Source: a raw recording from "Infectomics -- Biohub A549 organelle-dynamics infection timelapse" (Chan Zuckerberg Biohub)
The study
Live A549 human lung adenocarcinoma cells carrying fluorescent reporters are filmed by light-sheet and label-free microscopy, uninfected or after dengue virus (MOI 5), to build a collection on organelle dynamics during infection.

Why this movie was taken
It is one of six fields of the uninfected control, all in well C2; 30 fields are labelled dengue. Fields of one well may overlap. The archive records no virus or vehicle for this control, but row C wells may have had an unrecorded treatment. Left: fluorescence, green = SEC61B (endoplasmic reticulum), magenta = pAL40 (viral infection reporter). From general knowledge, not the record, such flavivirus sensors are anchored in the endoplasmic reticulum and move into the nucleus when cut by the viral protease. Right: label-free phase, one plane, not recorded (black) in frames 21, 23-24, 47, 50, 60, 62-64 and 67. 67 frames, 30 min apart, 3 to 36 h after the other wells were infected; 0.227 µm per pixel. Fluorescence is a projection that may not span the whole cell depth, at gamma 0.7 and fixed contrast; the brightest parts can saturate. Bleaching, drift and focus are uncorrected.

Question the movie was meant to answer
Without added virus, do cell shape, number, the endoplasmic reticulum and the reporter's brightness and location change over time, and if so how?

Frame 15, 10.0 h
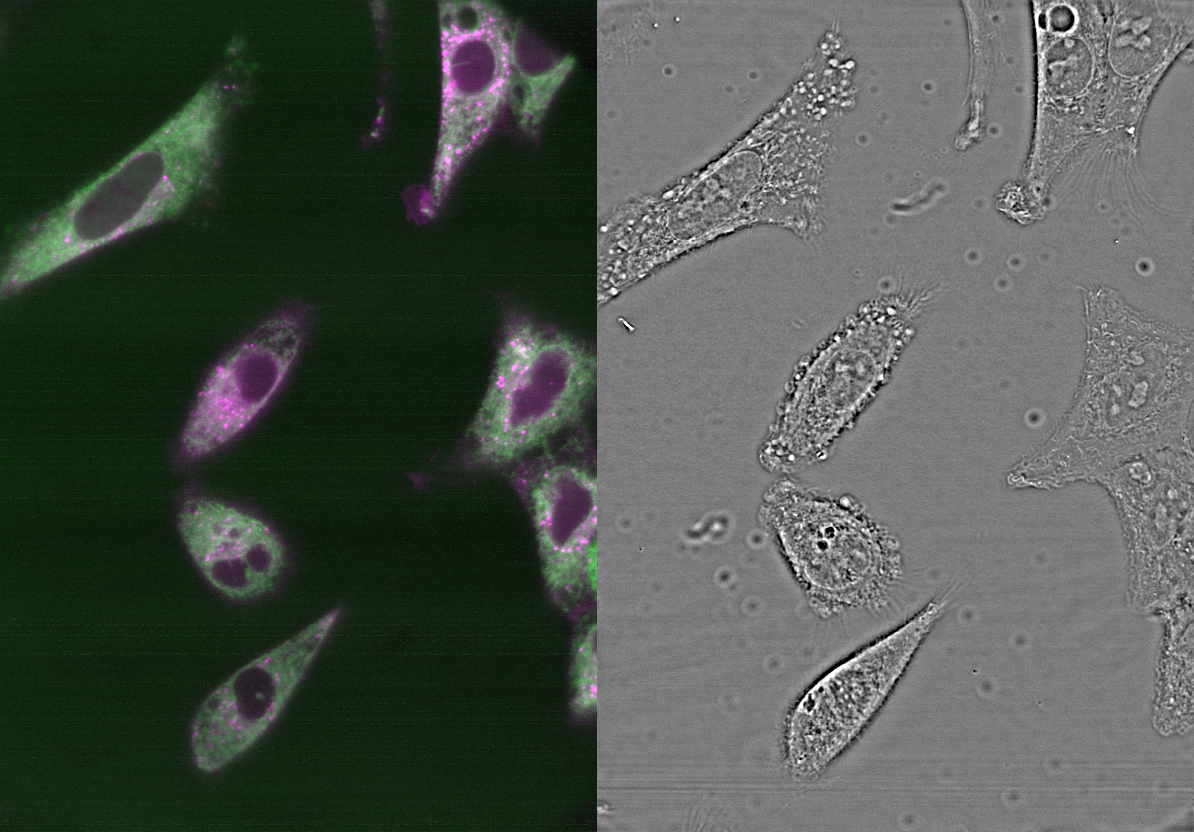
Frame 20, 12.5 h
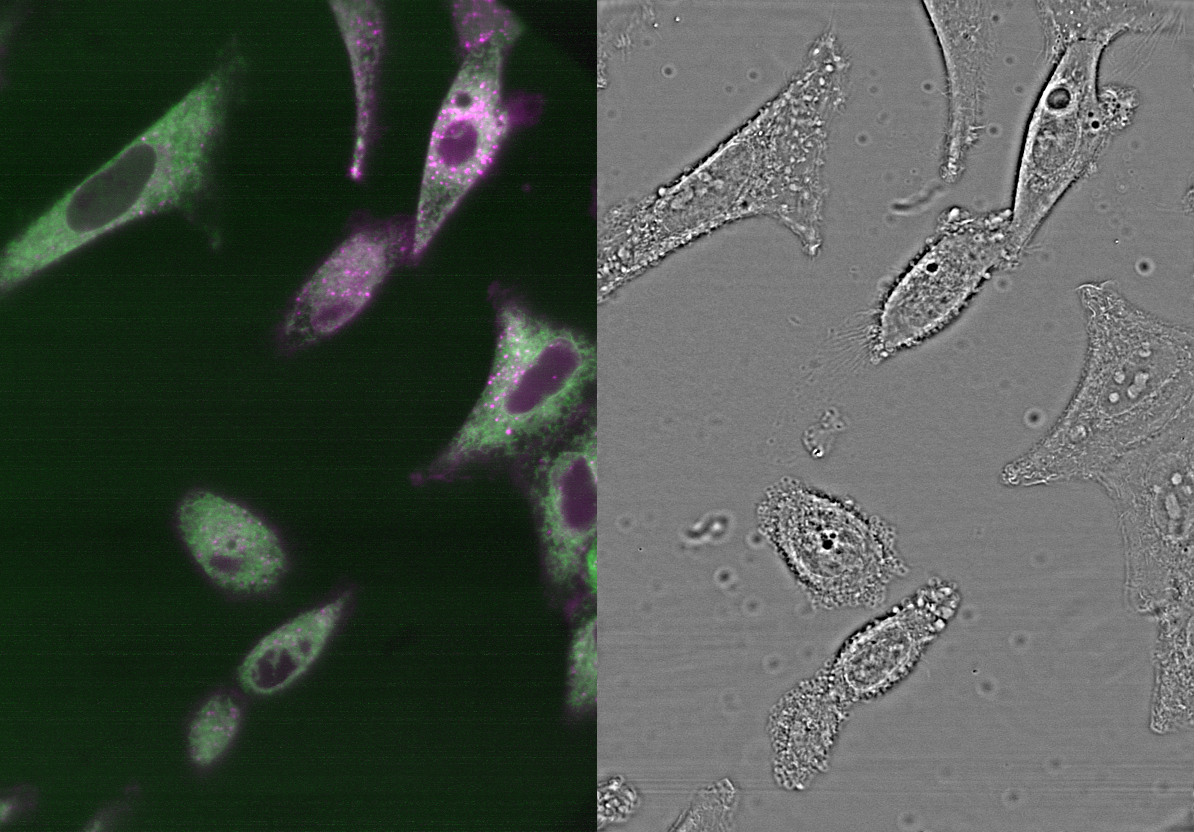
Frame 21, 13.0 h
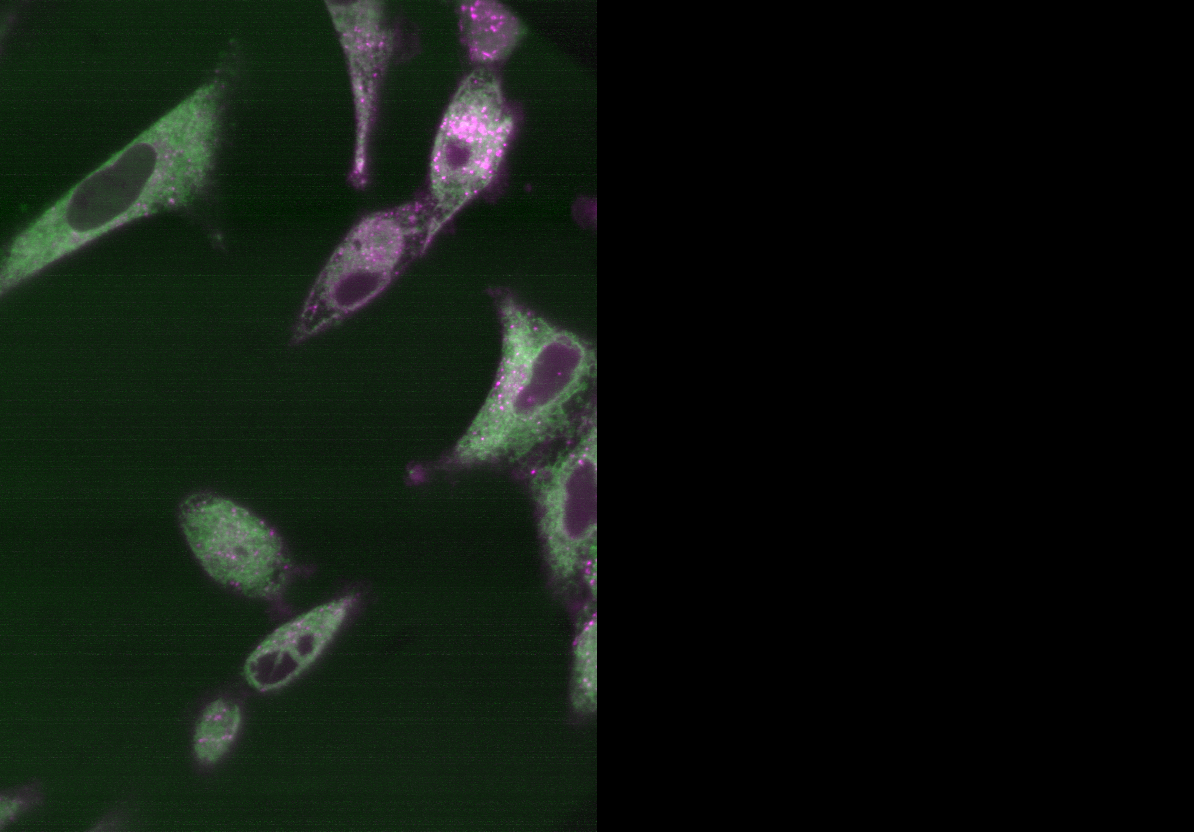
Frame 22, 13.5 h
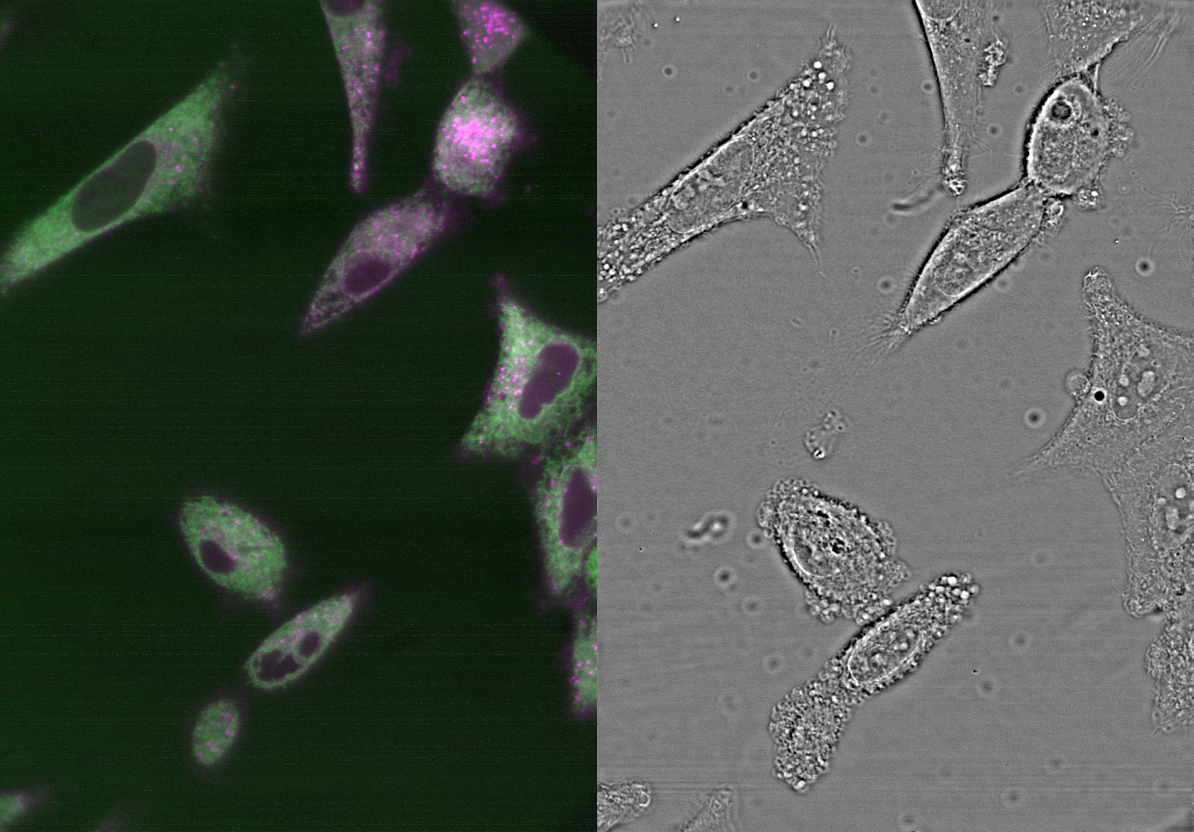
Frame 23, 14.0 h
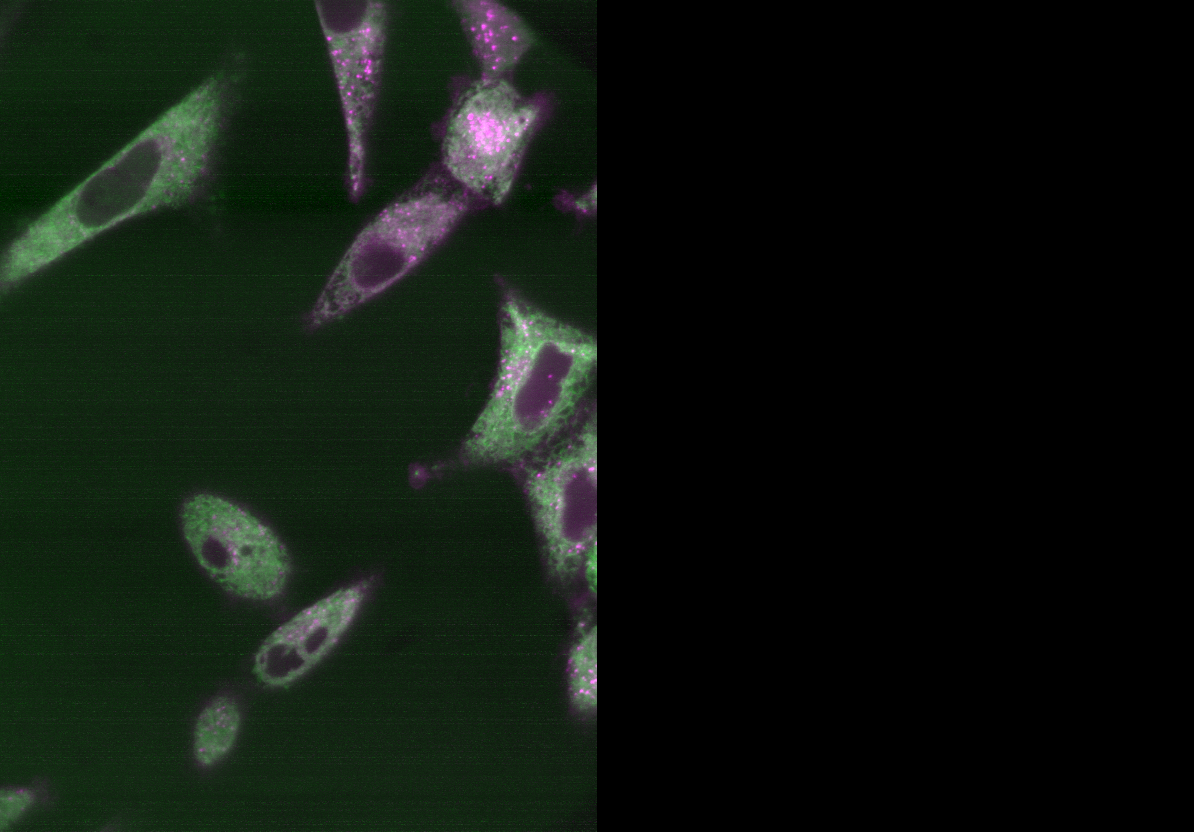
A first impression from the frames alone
A single long-lived pAL40 body moves with the nucleus, brightens, and is lost from view at mitosis. Frames show one compact pAL40 spot inside the nuclear outline from about 9.5 h. It turns and travels with the nucleus, stands out more over hours while diffuse nuclear pAL40 does not rise, and cannot be picked out once the nucleus is lost at 26.5 h. No matching SEC61B is resolved at it, and a SEC61B-bearing fold that meets it at 25.5 h largely goes while the spot stays. Inference: reporter or a fragment collects in an intranuclear body. Alternatives are a narrow envelope invagination or a vesicle pressed against the nucleus. It matters because a focal nuclear signal in a no-virus field could be scored as sensor activation.

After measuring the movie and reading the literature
Reporter speck rides with nucleus until division
In one cell given no virus, a bright speck of the infection reporter stayed inside the projected outline of the nucleus for about 18 hours, moved with it and brightened about threefold before its signal clipped, then could not be singled out when the cell divided; what it is remains untested.

The deciding tests, a z-stack with lamin, PML and lysosome labels, cannot be run here, so what the speck is stays open. What is seen rests on one cell, with similar specks in two others.

A broad cell at the right edge, born in the division at 4-4.5 h, carries one compact speck of the infection reporter within its nuclear outline. It is clear from 8 h and may be traced to 7-7.5 h, when two tiny specks are visible. It was fitted in 37 of 37 usable frames from 7.5 to 26 h, starting from positions checked by eye.

The speck travels with the nucleus: scatter is 4.6 µm in the dish but 0.9 µm in the nuclear frame. Translation explains most of this; in the first 12 h correcting for rotation adds little, and no cytoplasmic speck was tracked for comparison. Its peak rose threefold from 8 to 16 h while the diffuse nuclear reporter fell by a quarter. Later growth cannot be measured because the peak clips, and it is not steady. No SEC61B peak is resolved, though folds in the same nucleus are. Even so, a very slight SEC61B excess is present in 24 of 27 frames up to frame 36, which could be thin membrane.

At 26.5 h the cell has rounded, the nucleus is gone and many equally bright specks are mixed through it. By eye, neither daughter nucleus shows a comparable body, though faint specks occur and the automatic scan flags one. Dissolution is therefore not shown.

In the doubtful D2 field one cell has up to four nuclear specks, not singled out after division, but some lie at the rim beforehand. A C3 cell shows two for ten hours, one first seen at the rim, and they go without a division. Sampled views of the other movies gave no convincing match, but unverified automatic hits mean absence is not established. Plainly activated D3 nuclei fill evenly, so a lone speck should not be read as activation.

An intranuclear deposit is slightly favoured. A lysosome-like vesicle in an envelope pocket is nearly as likely: similar reporter-only specks fill the cytoplasm and one fold runs to the speck at 25.5 h. Projection alone could also place a vesicle above or below the nucleus inside its outline, or drop it from view at mitosis.

Nearest precedent opened: nuclear spheres of overexpressed proteins, absent in mitosis (PMC3795655); for the rival, late endosomes in nuclear invaginations (PMC5362417). The archive has no paper. What is left as new is one speck followed live for 18 hours without added virus: a scoring caution and a new case of a known kind.

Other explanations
1) Lysosome/late-endosome-like vesicle in a narrow envelope invagination or pocket, about 38%. For: many cytoplasmic pAL40-only puncta; folds in this nucleus (frames 5-9, 41-42, 45-47), one running toward the spot at frame 46; slight SEC61B excess in frames 10-36; rim spots in D2 and C3; published precedent. Against: no resolved SEC61B peak; at frames 41-42 the spur stops about 18-20 px (4 µm) short; folds come and go while the spot stays.
2) Vesicle pressed on the top or bottom of the nucleus, placed inside its outline by projection, about 10%. For: no z; cannot be excluded. Against: 18 h near one nuclear-frame place; overlying cytoplasm should add more SEC61B.
3) Camera defect, hot pixel or splice, <1%: it moves with the nucleus and similar spots occur elsewhere.
4) Protease activation of the sensor, about 1%: activated D3 nuclei fill diffusely; here diffuse signal falls.
Loss at mitosis: dissolution, mixing with equally bright puncta, and leaving the projected slab cannot be separated at 30 min.

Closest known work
Nearest opened: PMC3795655 (BCL-6/BCoR, passages read). Same: overexpressed protein forms nuclear spheres (BCoR mean 1.1 µm), spheroids are not seen in mitotic cells, and release at envelope breakdown is proposed. Differs: other proteins, mainly fixed cells. Left as new: one such spot followed live for 18 h in a sensor cell without added virus, n=1, if it is intranuclear.
PMC5362417 (passages read): Rab7 late endosomes enter envelope invaginations, under 0.4 loaded per cell; matches the main rival; no 18 h tracking in passages read.
PMC9640912 (FlavER, passages read): same sensor principle; mock U2OS cells show no rise in nuclear reporter; no nuclear punctum in passages read.
PMC4579783 (passages): nuclear-envelope-associated endosomes of limited mobility; toxin cargo.
PMC13399571 (passages): fluorescent proteins enter nuclei, possibly by autolysosomes.
PMC7563309, PMC8363911, PMC9243388: abstract openings only.

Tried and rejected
First tracker jumped to cytoplasmic puncta after frame 28; those values were discarded and the track redone from hand-checked positions. Automatic interior-spot counts missed the known spot in some frames (e.g. 17, 27, 37, 39) and the C3 pair at frames 42-62; they flag unverified spots in 24 of 247 nucleus-frames of the main movie, 29 of 607 in D2, 11 of 520 in D3, 5 of 110 in C3. Not used as rates. A SEC61B tether to the spot was tested: seen at frame 46, partly at 45 and 47, not at 41-42. The folder other3 was on disk without a known file name; it gave 10 of 342 automatic hits and is not counted. No cytoplasmic-punctum null for co-movement and no fit in the daughters was run.

